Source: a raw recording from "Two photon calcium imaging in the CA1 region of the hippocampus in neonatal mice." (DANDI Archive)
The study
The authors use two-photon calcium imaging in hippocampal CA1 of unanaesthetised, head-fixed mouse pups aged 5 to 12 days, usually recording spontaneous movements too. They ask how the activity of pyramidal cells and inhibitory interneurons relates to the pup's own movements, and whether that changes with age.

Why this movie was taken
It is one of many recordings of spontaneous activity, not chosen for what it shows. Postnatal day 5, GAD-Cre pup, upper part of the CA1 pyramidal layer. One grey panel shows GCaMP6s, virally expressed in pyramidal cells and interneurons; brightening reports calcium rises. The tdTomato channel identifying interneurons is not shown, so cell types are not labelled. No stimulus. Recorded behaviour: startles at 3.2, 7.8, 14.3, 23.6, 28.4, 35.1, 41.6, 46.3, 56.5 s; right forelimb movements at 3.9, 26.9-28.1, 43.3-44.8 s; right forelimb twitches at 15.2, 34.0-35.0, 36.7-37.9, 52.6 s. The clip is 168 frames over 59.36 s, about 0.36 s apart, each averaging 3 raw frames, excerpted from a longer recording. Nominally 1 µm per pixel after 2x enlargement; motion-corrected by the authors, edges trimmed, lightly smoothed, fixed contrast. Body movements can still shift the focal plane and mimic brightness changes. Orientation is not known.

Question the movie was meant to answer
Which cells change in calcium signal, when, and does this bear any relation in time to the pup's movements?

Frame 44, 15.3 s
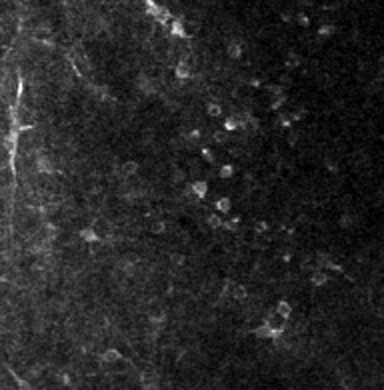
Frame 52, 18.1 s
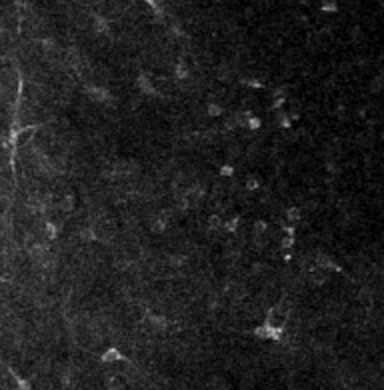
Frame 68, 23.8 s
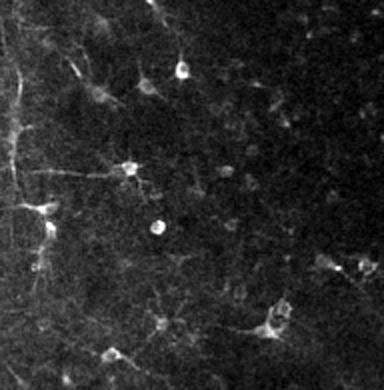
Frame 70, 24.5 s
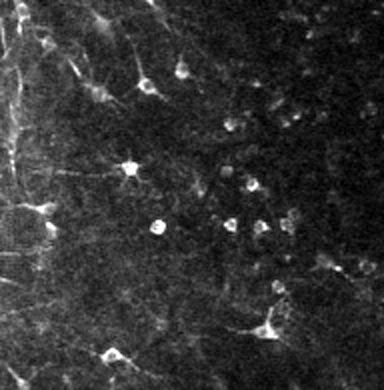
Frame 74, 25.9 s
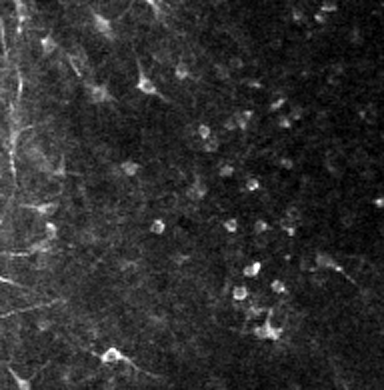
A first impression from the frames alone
The bouts around 14.3 and 35.1 s appear to replay the same order of small cells. Seen: at 14.9-15.3 s the triangular soma and a small cluster soma are bright while the ring-shaped soma is only faint. By 16.7 s the ring and a solid small soma next to it are intense and the first cells have dimmed. At 35.5 s the triangular soma and what appears to be the same small soma are bright with the ring faint. At 35.9 s the solid soma and the ring have risen, and by 37.0 s the ring is strong while the small soma fades. The positions match between bouts about 20 s apart. Established knowledge: replay-like sequences in rodent hippocampus are generally reported to mature later than this age. Inference: a fixed circuit latency, intrinsic excitability differences or different indicator kinetics could give a repeated order this early. The second bout is faster, and only two repetitions are visible, so chance is not excluded.

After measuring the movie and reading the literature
No fixed firing order shown across bursts
In one 5-day-old mouse pup, four hippocampal cells lit up in roughly the same order in two bursts, but those were the only two bursts of ten movements in which all four fired, and the order held in only one of three other bursts where part of it could be checked, so replay is not shown.

The tests that would decide this, onsets at the raw frame rate in every startle of the full recording with cell types known, cannot be run here. The clip averages three raw frames and is about 4% of the recording.

What is seen: the same four CA1 somata are active in both bouts, with at most 0.2 px of in-plane movement. By half-rise, the triangular and cluster somata precede the solid and ring-shaped somata in both. The first reader's coarse order is therefore correct for those two bouts. The finer order is not kept. In the first bout the cluster soma starts alone, before the annotated startle and 1 s ahead of the triangular one; in the second all four start within 0.32 s, under one frame, and ring and solid swap at 20% rise. Both bouts begin with an unusually low focus-proxy frame, which with averaging limits how far such small lags can be trusted.

Those are the only 2 of 10 movement windows in which all four fire. Three other bouts test part of the order: at 7.8 s a small ring event follows the other two by over 1 s, as claimed; at 41.6 s the ring ties with the cluster soma and precedes the triangular one, against the claim; at 56.5 s solid and triangular tie. Triangular and cluster somata each lead in 3 of 8 bouts and tie in 2.

Choosing by eye matters. At least one such four-cell pattern appears in 97% of shuffles of the nine shared cells, and the correlation of this bout pair is not significant once the best of 25 pairs is allowed for (p 0.087 onset, 0.61 half-rise).

Evidence against my reading: there are more consistent quadruples than usual (69 v median 16, p 0.016), bouts in this clip correlate at about 0.2, and the half-rise correlation survives removal of the four cells (0.17, p 0.005). It is fragile: 5 of 15 settings reach p 0.05 on each measure, it weakens without the 35.9 s bout, and by onset order it is absent from 5 of 5 other movies. Half-rise reached p 0.013 in 1 of 5, uncorrected. A synthetic sequence was readily detected.

The passages of the source paper that I read contain no order analysis. The nearest paper, PMC9762703, finds co-activation motifs at P4 but does not test order. Replay in rats emerges from P17 to P32.

Verdict: a coarse two-bout resemblance is real; a fixed repeated sequence or replay is not supported. 'Not real' below refers to that sequence. Variable recruitment is the best account (about 75%), a weak latency preference the main rival (about 20%). Cause is untested.

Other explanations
1. A weak latency preference of some cells, without a stored sequence: about 20%. FOR: the AGAINST items above. AGAINST: p at or below 0.05 in only 5 of 15 settings for onset and 5 of 15 for half-rise; with stricter criteria the chosen pair keeps 3-5 cells, onset rho 0.00 or undefined, half-rise 0.20-0.60. Without the 35.9 s bout p is 0.06 (onset) and 0.17 (half-rise); without 15.6 s, 0.085 and 0.005; thinned to more than 40 px, median p 0.25 and 0.06.
2. Replay or preconfigured sequence: about 2%. The decisive test (many bouts at raw rate, with an experience template) cannot be run here.
3. Indicator kinetics or multi-step rises: may make R look late; cannot be separated without raw frames and cell labels. The 41.6 s bout, where R precedes T, argues against fixed kinetics alone.
4. Focus shift: both chosen bouts begin with one of the three lowest focus-proxy frames (frame 42, 0.762; frame 100, 0.751; median 0.827), recovering within about 1-4 frames. It could blur onsets, especially in bout 2, where all four rise in those frames. It is unlikely to make transients lasting seconds. Not excluded for onset order.
5. Different cells at different depths: positions and shapes match, depth untested.

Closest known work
Nearest: PMC9762703 (opened by keyword), two-photon CA1 in mouse pups at P4, P11 and P18. Same: spontaneous bursts imaged cell by cell, with a search for recurring patterns; 5.9 motifs at P4, 2.5 at P11, motif repetition higher only by P18. Differs: motifs are co-activation patterns, not order within a burst; its model of random cells in random order concerns the second week; no startle alignment. Left as new: only the question of weak latency order at P5, which this clip does not establish.
PMC6408330 (opened): rat replay emerges gradually from P17 to P32; electrophysiology on a track.
PMC11438871 (opened): cites preplay motifs recruited for linear tracks from P17 and for discrete locations from P15.
PMC7438055 (opened): event-detection method on similar data; no firing order in the passages read.
PMC4949683 (opened): early-born GABA hub cells in CA3 slices, possible fixed leaders; not tested here.

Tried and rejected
Rank-shuffle test with a synthetic fixed order as control: 0.5, 1 and 2 frames of jitter gave mean rho 0.82, 0.56, 0.23, none reached by 200 shuffles. Fifteen threshold and window settings; bouts defined from activity in six movies; leaving bouts out and spatial thinning; best-of-pairs correction, removal of the four cells, pairwise order in every bout, focus proxy. Latency correlations with x, y and amplitude change sign between bouts. The automatic onset of P at frame 40 is a small early event (4 x noise) that would put P first with S; hand ROIs with half-rise times ignore it.
NOT RUN: onsets at the raw 8.4 Hz rate, every startle of the full recording, cell-type split, neuropil removal beyond local background.

